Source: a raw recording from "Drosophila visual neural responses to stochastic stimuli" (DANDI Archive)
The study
The authors manipulate ion channel expression in single cell types of the fly motion-detection circuit and ask how the timing of excitatory and inhibitory inputs sets the speed tuning of motion detection. Direction-selective T4 cells receive excitation from Mi1 and Tm3 and inhibition from Mi4 and CT1.

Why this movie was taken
It is one of many recordings made to measure visual responses of identified neurons in control and manipulated flies; it was not chosen for what it shows. It shows Mi1 neurons in the optic lobe of a living female Drosophila overexpressing the potassium channel slowpoke in Mi1. Two-photon imaging (930 nm) of GCaMP6f, brighter when calcium rises; one grey panel. Visual stimuli were used in the session, but what was shown during this clip, and when, is not stored. The clip is an excerpt (raw frames 9413-10192 of 11576), four raw frames averaged per frame, 195 frames, 0 to 59.69 s at the stated 13 Hz (the series header says 3 Hz, taken to be an error). Scale not recorded. Frames appear already motion-corrected, so black margins and jumps may occur; slight smoothing, fixed contrast. Horizontal stripes or uniform flicker are probably stray stimulus light.

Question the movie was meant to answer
Does calcium fluorescence in these Mi1 neurons change over time during the session, and if so where and with what time course?

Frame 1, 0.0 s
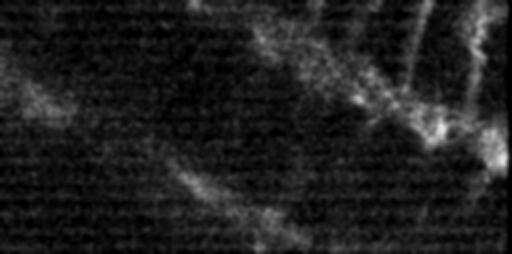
Mi1 neurons carry the brightness-increase (ON) signal through the fly's medulla, with one cell in each visual column. From other work, light hyperpolarizes photoreceptor-driven L1, L1 then releases less inhibitory glutamate, and Mi1 depolarizes. Calcium entry drives acetylcholine release onto T4 dendrites in layer M10, where excitation from Mi1 and Tm3 must be timed against inhibition from Mi4 and CT1. These Mi1 cells overexpress slowpoke, a potassium channel opened by depolarization and calcium, which could hasten repolarization and so change how long each calcium signal lasts. GCaMP6f reports that calcium, smoothed by the indicator's own kinetics.

Here Mi1 arbors from neighbouring columns line up into an oblique layer, and thin neurites running across the layers join it from one side. A dimmer, roughly parallel band is probably a second Mi1 arbor layer; Mi1 branches in M1, M5 and M9-10, but I cannot assign these two with certainty. Fluorescence is strongest in a few clumped, probably varicose arbors at one end of the main layer, and one neurite is brighter than its neighbour. That unevenness may reflect resting calcium, indicator level or focal depth, so a single frame cannot tell whether any cell is responding; changes over time in the same arbor will.

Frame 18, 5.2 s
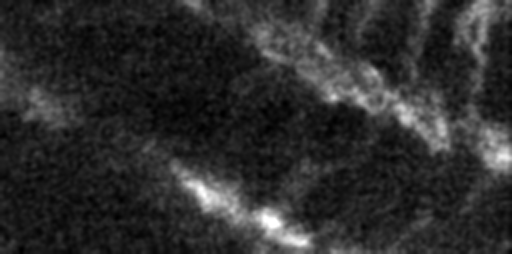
Mi1 calcium changes within about a second here, and not uniformly across the columns. The arbors first dim, then by 2.5 s the columns at one end of the main layer brighten sharply, together with their neurites and a process leaving the layer's far side, while the second layer rises more modestly. By 3.4 s the main layer has fallen back. A brief rise along several parts of the same cells fits a transient depolarization opening calcium channels, followed by repolarization and calcium clearance; slowpoke could speed that, but without a control I cannot say.

Near 2.8 s the stray-light stripes vanish and the stray light starts to fluctuate, darkening at 3.4 to 3.7 s and turning bright by 5.2 s. Both layers dip at 3.7 s and climb by 5.2 s, the second layer to more than twice its starting brightness. In other work Mi1 depolarizes when light increases and hyperpolarizes when it decreases (PMC6079023), so screen brightness probably drives this. However, a faint process between the layers appears and one neurite fades, so a focal shift could account for part of the second layer's gain.

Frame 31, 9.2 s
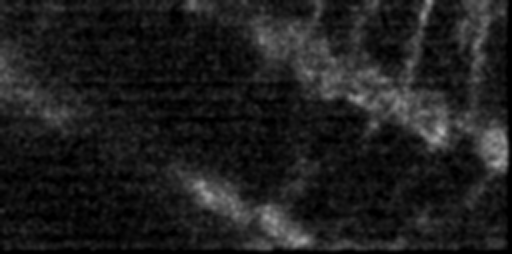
Mi1 calcium stays high in the second layer until about 8.3 s, while faster swings ride on it in both arbor layers. The arbors dim slightly at 5.8 s as the neurites blur, then peak together at 6.2 s, lose about a third within 0.3 s, and brighten again at 6.8 and 8.0 s. Near these peaks thin processes extend from the main layer toward the second, supporting the idea that these are two arbor levels of the same Mi1 cells.

Shared rises fit depolarization spreading through each cell and many columns, as broad changes in light could cause, and the stray light is still fluctuating here. GCaMP6f can report such swings, with a half-decay of about 0.4 s in fly motor terminals (PMC4846379). Neurites sharpen at the peaks, most at 6.2 s, so better focus adds to them.

Stripes return near 8 s, about 5 s after they vanished, and the second layer then loses more than half its brightness by 9.2 s. One neurite stays distinct as the arbors dim, so calcium probably drops as Mi1 repolarizes.

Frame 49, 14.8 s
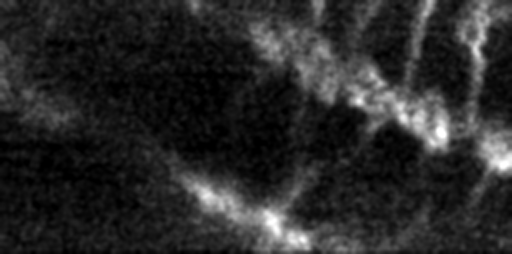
Mi1 calcium stays low in the second layer's near columns for about 4 s, then climbs sharply as the stray-light stripes vanish at 12.9 s. The main layer is less quiet before that: its outermost arbor brightens near 10.5 s, and again at 11.4 s together with columns at the foot of one neurite. That neurite and the process continuing beyond the main layer are sharp from 11.4 to 12.0 s, so a focal shift probably contributes. The second layer's far segment is brighter than its near columns at first, so columns differ or the focus drifts.

The second layer's compact arbor more than doubles between 12.6 and 13.2 s. The main layer dips at 13.5 to 13.8 s before brightening within a second. By 14.8 s its end columns, a neurite and the inter-layer processes are all bright; the far segment is not, which argues against a uniform gain change.

The stray light darkens at 13.5 s and is brightest at 14.5 s, just before the arbors peak, as expected of an ON cell following the screen. The same order followed the stripe loss at 2.8 s. Movement locked to the stimulus remains possible.

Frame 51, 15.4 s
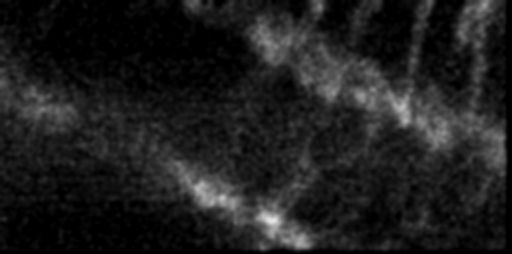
Mi1 calcium probably starts to fall within 0.3 s of the 14.8 s peak, but brain movement contributes to what follows. By 15.1 s the main layer's end columns have lost about 40% of their brightness, and the outermost arbor and neurites up to about half, while the bright varicosities keep roughly the same arrangement. That fits repolarization closing calcium channels while pumps and buffers clear calcium. GCaMP6f halves in about 0.4 s in fly motor terminals (PMC4846379), so calcium alone could just explain the end columns, whereas movement probably exaggerates the larger drops. The stray light passes its maximum at 14.5 s and is dark by 15.4 s, so loss of ON drive is a likely cause. The second layer dims less, so the decline is uneven between arbor levels.

By 15.4 s the end columns have lost their varicose detail, and a different bright arbor stands out at the foot of one neurite. The second layer's far segment brightens slightly as the main layer stays dim. Separate columns could be responding in opposite directions, but the changed arbor pattern makes a tilt or depth shift at least as likely. The earlier peak may therefore owe part of its size to focus.

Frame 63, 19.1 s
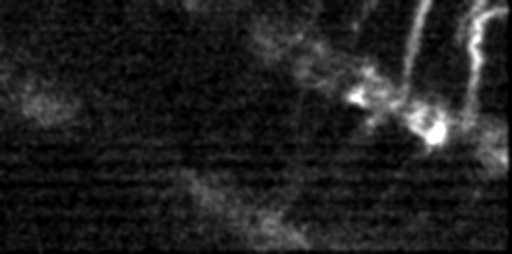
Mi1 signals shift from one arbor level to the other as the stray-light stripes return at about 17.8 s. Both layers dim by 16.0 s and partly recover by 17.2 s while the light still fluctuates. Between 17.8 and 18.5 s the main layer's end columns and two neurites brighten abruptly, and by 19.1 s one end arbor is brighter still. The second layer's near columns hold until 18.2 s and then lose about half their brightness by 18.8 s, as they did after the stripes returned near 8 s. Columns farther along the main layer also fade.

Striped and fluctuating light have now alternated in blocks of about 5 s, and the second layer is bright mainly in the fluctuating ones. Flicker therefore probably keeps calcium high at that level, and steady light lets it fall.

Depolarization spreading through Mi1 should raise calcium at both arbor levels, so the opposite change in the end columns is not simply a shared response. The neurites turn crisp, one showing a bend, and a ring-like arbor appears, as expected if other branches enter focus. Further brightening of that arbor could still include local calcium entry.

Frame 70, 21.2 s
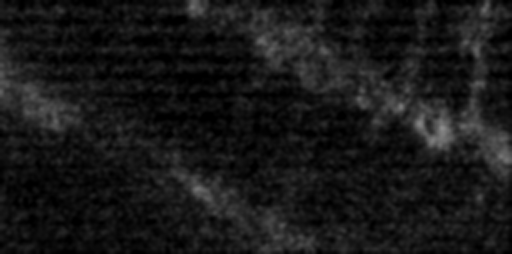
Mi1 calcium in the main layer probably finishes its surge and then falls over about 1.5 s, while the second layer stays low. At 19.4 s the rise reaches the outermost end arbor and columns farther along the main layer, but the second layer's near columns barely change. Processes leaving the main layer's far side sharpen at the same moment, so focus still contributes.

From 19.7 s the main-layer arbors dim stepwise to 21.2 s. The ring-like arbor keeps its place and outline as it fades, making this decline better evidence for falling calcium than the abrupt 15.1 s drop. Repolarization closing calcium channels, followed by buffering and extrusion, would produce such a decay; in other work Mi1's response to a light step also sinks to a plateau within 2 s (PMC6845231). The second layer's near columns, already dim since 18.8 s, slip further near 20.6 s and do not recover by 21.2 s. Both layers are therefore low after about 3 s of steady stripes. One neurite fades well before its neighbour, and both finally blur, so some depth drift probably remains.

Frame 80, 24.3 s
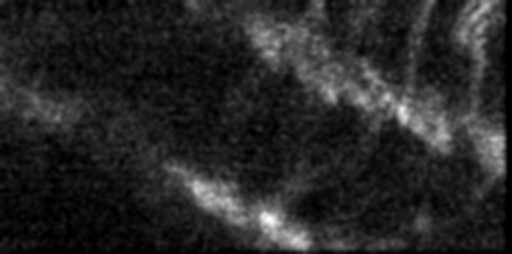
Mi1 calcium probably climbs in neighbouring columns of the second layer over about 2.5 s, fastest between 22.5 and 23.4 s, as the stripes vanish at 22.8 s. One compact arbor there is visible from 21.8 s and intensifies in place through 24.3 s, as sustained calcium entry in a depolarized cell would produce. The far segment instead brightens briefly at 21.8 s and then fades, so this is not a uniform gain change.

The main layer rises at 22.2 s, dips near 23.1 to 23.4 s and recovers strongly by 24.3 s. The stray light darkens at 23.1 s and then brightens, so this dip and recovery fit an ON cell following the screen. Movement contributes: the ring-like arbor gives way to an elongated pattern, and a faint process beside the second layer appears at 23.4 s.

For the third time stripes fade, the second layer rises, and the main layer dips and recovers, about 10 s after the last stripe loss. A repeating stimulus is therefore likely, though it could also trigger movement. Slowpoke's effect on the timing still needs a control.

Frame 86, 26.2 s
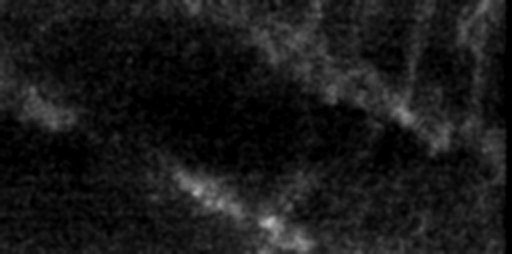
Mi1 calcium probably falls from its 24.3 s high over about 2 s, with the main layer leading. Its columns are already dimmer by 24.9 s, while the second layer's compact arbor stays near full brightness until then and drops by 25.2 s. The arbors largely keep their places, and that compact arbor fades without moving, as expected if repolarization closes calcium channels and buffers and pumps clear what entered. The later second-layer drop suggests slower clearance or longer entry there.

The decline is not smooth: neurites and main-layer arbors regain crispness at 25.5 s before dimming again, so small depth shifts are superimposed. The stray light drops abruptly at 25.5 s and stays rather low to 26.2 s, so reduced ON drive probably adds to the later fall. The second layer's far segment changes little through this decline, so it stands out at 26.2 s only because the other arbors have dimmed. Its columns seem less engaged by whatever drives the others.

A main-layer dimming within about 0.6 s has now followed all three recoveries, consistent with a repeating stimulus but also with movement locked to it.

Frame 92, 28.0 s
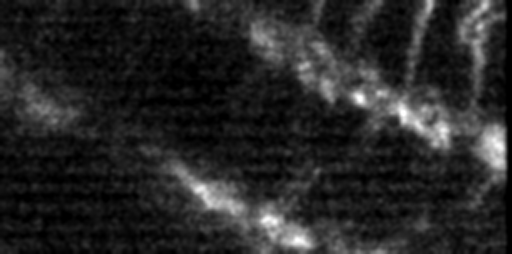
Mi1 calcium probably keeps falling for about 1.2 s, then surges within 0.6 s. Both arbor layers sink to their dimmest at 27.4 s, in keeping with repolarized cells clearing calcium; the stray light is also low until then. At 27.7 s, as steady stripes and a higher light level return, the second layer's near columns brighten clearly while the main layer rises only modestly. By 28.0 s the main layer has jumped along most of its length, most strongly in its end columns. The second layer's far segment changes little, so this is not a uniform gain change and fits depolarization of many, but not all, columns by a step up in light.

Focus contributes: neurites turn crisp and the ring-like arbor reappears, as at 18.5 to 19.1 s. That earlier rise also followed returning stripes, about 10 s before this one. The cycle therefore seems to have two active moments: the second layer rises when the light starts to fluctuate, and the end columns surge when steady light returns. A stimulus could drive both, but so could time-locked movement.

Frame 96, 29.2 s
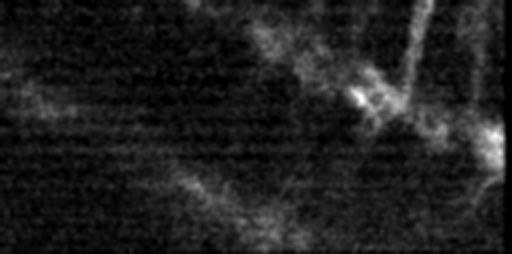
Mi1 calcium probably falls within about a second of the 28.0 s surge, but not in step across the arbors. The second layer fades first, clearly by 28.3 s and further to 29.2 s, as it has each time steady stripes returned. The outermost arbor of the main layer still climbs to a peak at 28.6 s before dropping by 28.9 s, and columns at the foot of one neurite also peak then. The ring-like end columns lose their bright varicosities from 28.3 s. Repolarization and calcium clearance could produce these declines, with some cells peaking later than their neighbours.

A depth shift is superimposed: the neurite whose foot brightens stays bright as its neighbour fades, and at 28.6 to 28.9 s it appears to run through the main layer and emerge as a strand heading toward the second, as expected of a Mi1 axon linking its arbor levels. Its persistence as other arbors dim argues against a uniform signal loss, but means focus favours those columns.

A bright outermost arbor beside a faded second layer was also seen at 19.4 to 19.7 s, consistent with a repeating stimulus or stimulus-locked movement. The main layer led the 24.3 s decline, so that order is not fixed.

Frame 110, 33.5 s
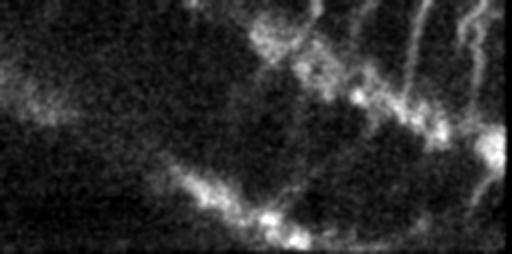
Mi1 calcium stays low overall until the stripes vanish at 32.9 s, then rises strongly at both arbor levels. One brief exception comes at 30.2 s, when most of the main layer and its neurites brighten for a single 0.3 s step and the second layer gains a little; the neurites brighten as much as the arbors, so this is probably refocusing at least in part. The second layer's near columns creep up from 31.4 s, and its far segment peaks near 32.0 s and fades.

The main rise follows the stripe loss: the second layer's compact arbor doubles between 32.6 and 33.5 s, as renewed calcium entry would produce. The main layer is dim at 32.9 s, then jumps along its length by 33.2 to 33.5 s. At the dip, processes leaving its far side sharpen while its arbors dim, and at 33.5 s neurites and inter-layer strands are crisp too, so focus probably shapes both.

This is the fourth rise with stripe loss, each about 10 s after the last. The small earlier climb shows that some second-layer calcium change precedes it, but most of the increase comes with the fluctuating light.

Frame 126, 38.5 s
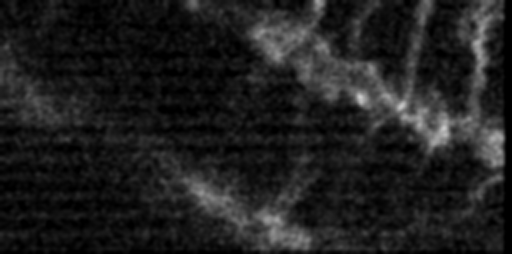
Mi1 calcium declines unevenly for about 3 s after the 33.5 s rise, stays high in the second layer, then surges at both arbor levels as the stripes return. Most main-layer columns remain bright at 34.5 s, although the outermost arbor has begun to dim; they fade to 36.0 s and partly rebound by 36.6 s, soon after the stray light brightens at 36.3 s. The second layer's compact arbor stays bright in place for about 5 s, as sustained calcium entry under flickering light would produce.

Stripes return at 37.8 s. At 38.2 s the end columns and outermost arbor nearly double and the compact arbor is still bright; by 38.5 s all have dropped, the compact arbor by nearly half. The end-column surge is as strong as the one at 28.0 to 28.6 s for the ring-like arbor, and comes about 10 s after it, so it fits the repeating cycle.

One neurite brightens sharply in the same frame as the surge, and so brief a peak is faster than GCaMP6f normally falls. Refocusing therefore probably enlarges it; slowpoke's role in the slower decay remains untested.

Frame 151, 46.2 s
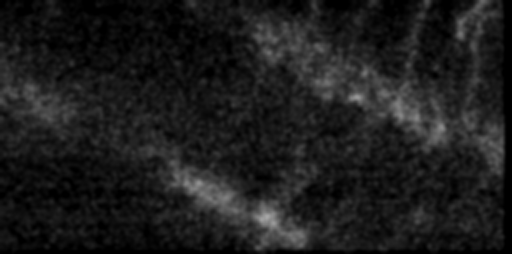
Mi1 calcium peaks first in main-layer columns under steady stripes and then at both arbor levels once the light fluctuates. The end columns and outermost arbor are bright again at 38.8 to 39.1 s, reach a low at 39.7 s, and rise from 40.0 s to a peak near 40.9 s while the second layer's near columns stay dim. The ring-like arbor is still recognisable as it fades by 42.5 s, as expected if repolarization closes calcium channels and pumps clear calcium.

Stripes vanish at 43.1 s, about 10 s after the previous loss, and the second layer's near columns brighten by 43.4 s. Both layers dip at 43.7 s, when the stray light is dark, and both are bright at 44.9 s, soon after it brightens. Both then lose roughly half of that brightness by 46.2 s, while the stray light is mostly low. Changes shared between layers and following the light fit an ON cell depolarizing and repolarizing with the screen.

The dip and recovery repeats for a fifth time. Neurites sharpen at 40.9 and 44.9 s, so refocusing probably enlarges these peaks. Slowpoke's effect remains untested.

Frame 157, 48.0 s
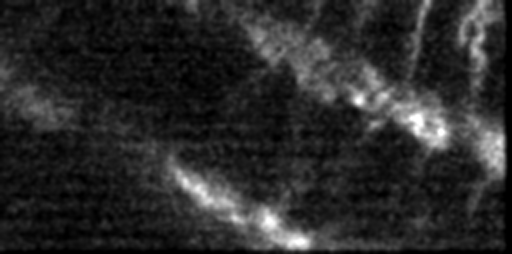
Mi1 calcium probably sinks for about 1.5 s, then surges in both arbor layers within 0.3 s. The main layer's brief partial rebound at 46.8 s does not last, and its columns are dim by 47.4 to 47.7 s. The second layer stays brighter than the main layer's end columns through this decline, consistent with longer calcium entry or slower clearance there. At 48.0 s the end columns, the outermost arbor and the second layer's near columns brighten together, while its far segment barely changes. That argues against a uniform gain change and fits depolarization opening calcium channels in particular columns; GCaMP6f can rise this fast.

The stray light is dark at 47.4 s and recovers by 48.0 s as stripes return, so a step up in light is a likely trigger for these ON cells. Neurites and far-side processes also turn crisp and the ring-like arbor reappears, so refocusing probably enlarges the jump. Surges near 18.2, 28.0 and 38.2 s came with returning stripes too, each about 10 s apart. Stimulus-locked movement remains possible.

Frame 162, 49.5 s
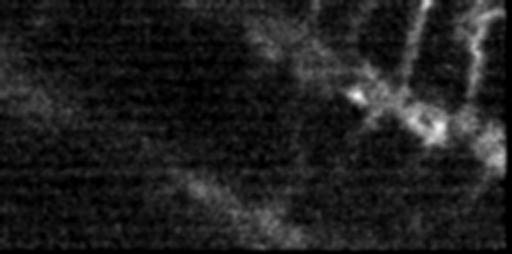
Mi1 calcium probably falls first in the second layer and only later in the main layer's end columns. The second layer's near columns lose their bright varicosities by 48.3 s and fade in place to 49.5 s, as repolarization followed by calcium buffering and extrusion would produce. The ring-like arbor instead stays bright to about 49.2 s before dimming, while columns farther along the main layer fade by 48.6 s, briefly regain some brightness and sink again. Calcium entry may last longer in the end columns.

Depth shift also contributes: the outer neurite's loop gives way to a single kinked process, and both neurites stay bright as the second layer blurs. A tilt could therefore exaggerate the split between layers.

The second layer has faded within about 1.5 s of each return of the stripes, near 8, 18, 28 and 38 s as well as here, while parts of the main layer stayed bright. Its slower fall at other moments is therefore not a fixed property of that arbor level, which favours a difference set by the stimulus, or by movement locked to it.

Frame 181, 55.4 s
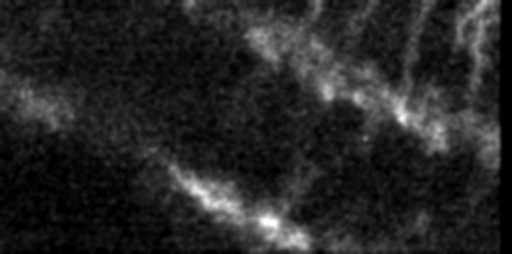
Mi1 calcium probably falls in the main layer and then rises in the second layer before the main layer recovers. Columns farther along the main layer stay bright from about 49.8 to 50.5 s, when the second layer's far segment also brightens, and both subside by 51.4 s. The end columns and outermost arbor flare once more at 52.0 s with a sharp neurite. As stripes vanish at about 52.9 s, the second layer's near columns brighten strongly, more than doubling by 53.2 s. They stay bright in place to 55.4 s, as sustained calcium entry in depolarized cells would produce.

The main layer dips near 54.2 s, when the stray light is dark, but its neurites also fade and blur, so defocus probably causes part of this. It recovers by 55.4 s, just after the light brightens, when both layers are bright.

This is the sixth dip and recovery, again after a stripe loss 10 s from the last, so a repeating stimulus looks very likely. The ring-like arbor, still recognisable at 52.3 s, gives way to an elongated pattern with a bright spot at a neurite's foot, much as at 24.3 s. The two phases therefore probably sample slightly different depths, so movement locked to the stimulus may exaggerate the alternation between layers.

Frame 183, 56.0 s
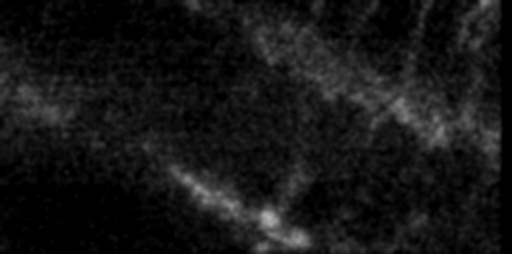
Mi1 calcium probably falls in both arbor layers together over about 0.6 s, ending the recovery seen at 55.4 s. The second layer's near columns and compact arbor fade stepwise while keeping their places, as expected if repolarization closes calcium channels and buffers and pumps then lower calcium. A decay this quick is plausible for GCaMP6f. The main layer dims along most of its length and loses the bright spot at a neurite's foot.

The process rising beside the second layer keeps most of its brightness, and a thin far-side process of the main layer becomes distinct, so signal is not lost uniformly. However, the neurites entering the main layer also fade and its arbors blur, so a depth shift probably enlarges the drop there.

The main layer led the 24.3 s decline and the second layer lagged after 33.5 s, but neither shows clearly here. The lag is therefore not a fixed property of that arbor level, and slowpoke's share remains untested.

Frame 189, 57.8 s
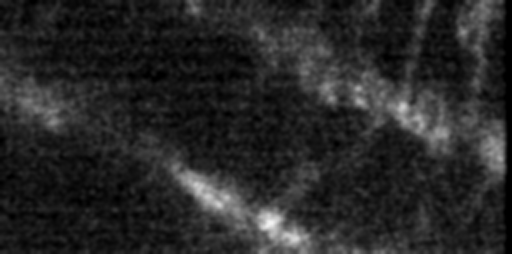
Mi1 calcium probably dips and then surges in both arbor layers within about 0.3 s at the end of this interval. A briefer rise comes first: at 56.9 s the main layer's end columns and the second layer's near columns brighten while its far segment dims, and by 57.2 s the gain is lost. The stray light flashes bright at 56.6 s, one step before this rise, so the arbors respond after the light has already dimmed again, as calcium in an ON cell should and as leaked light would not. Neurites and far-side processes sharpen too, so refocusing may add to it.

At the 57.5 s low, both neurites stay distinct while the arbors are faint, which favours repolarization and calcium clearance over defocus alone. By 57.8 s the end columns, the outermost arbor and the second layer's near columns are bright again, as depolarization opening calcium channels would produce. Stray light lifts the space between layers slightly, but the arbors gain much more.

Stripes return with this surge, as near 18, 28, 38 and 48 s. That fifth match at 10 s spacing strengthens the case for a repeating stimulus, though stimulus-locked movement could share the timing.

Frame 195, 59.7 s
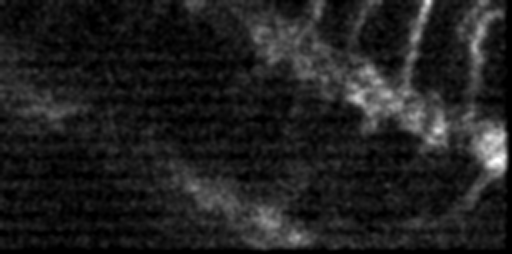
Mi1 calcium peaks in the main layer only after 57.8 s, so that note caught the surge at its start. By 58.2 s the end columns and outermost arbor are far brighter, while the second layer's near columns merely hold. The ring-like arbor stays bright at 58.5 s as the outermost one dims, then fades by 58.8 s with the second layer, which loses about half, as repolarization and calcium clearance would produce.

A smaller rebound at 59.1 s is largest in the outermost arbor, with some gain in the end columns. By 59.7 s the outermost arbor is bright beside a faded second layer, much as at 19.4 to 19.7 and 28.6 s, and a strand curves from it toward the second layer. Crisp neurites there suggest a depth shift contributes.

Overall, the second layer's near columns are bright in the fluctuating-light blocks and dim under steady stripes, in a 10 s cycle, while main-layer columns surge when the stripes return. A repeating stimulus is very likely, but stimulus-locked movement could shape the amplitudes, and slowpoke's effect cannot be judged without matched controls.

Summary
Mi1 neurons carry ON signals through the medulla, one cell per column. From other work, light depolarizes Mi1, calcium enters, and acetylcholine released in M10 excites T4; slowpoke should hasten repolarization. GCaMP6f here reported repeated, uneven rises in two arbor layers, probably of the same cells, although their identities are not certain.

Stray light shows that the stimulus alternated in blocks of about 5 s, steady (striped) then fluctuating at the same mean level, repeating every 10 s. The second layer's near columns rose each time the fluctuating light began, near 2.8, 12.9, 22.8, 32.9, 43.1 and 52.9 s, stayed roughly twice as bright during each block, and fell within about 1.5 s of the stripes' return. Main-layer end columns instead surged as the stripes returned, near 18.2, 28.0, 38.2, 48.0 and 58.2 s, then declined. Within the fluctuating blocks both layers followed the light by about 0.3 s or less. Neurites sharpened and blurred throughout, so depth shifts altered many amplitudes.

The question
Yes, with limits. Mi1 fluorescence changes over time with a 10 s cycle, if the stated 13 Hz is right, clearest in the second layer's near columns; its far segment hardly follows the cycle. At 19.1 s two main-layer arbors are bright while the second layer is faint; at 29.2 s the outermost arbor stands out; at 48.0 s near columns and end columns are both bright; at 59.7 s the second layer has faded again. Calcium is the likely source of much of this, because arbor brightness depends on stray light one frame earlier, which leaked light or random movement would not produce. How much of the main-layer change is calcium is less clear, because the neurites change with it. A control fly and another slowpoke fly from the dataset show a similar 5 s alternation and brighter arbors under fluctuating light, so the response is not peculiar to slowpoke. Slowpoke's effect on its timing cannot be judged from single clips with unmatched planes.

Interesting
1. The second layer is bright under flicker but dim under steady light of the same mean brightness. An ON cell that responds more to increments than decrements would raise its average calcium this way. Moderate confidence; test with logged flicker of varied contrast at fixed mean light.

2. The main layer behaves differently, peaking when steady light returns, sometimes from a dark moment. It could reflect a response to that step, layer-specific calcium handling, or a tilt locked to the stimulus. Low confidence in the cause; test by volumetric imaging with a co-expressed calcium-insensitive red marker.

3. Neighbouring columns differ, as when the outermost arbor peaked at 28.6 s after the ring-like one, and the second layer's far segment barely joined in. Receptive-field position, depth, or unequal slowpoke or GCaMP6f levels could cause this. Low to moderate confidence; test by mapping each column's receptive field, then comparing its decay time with control flies and measured slowpoke expression.

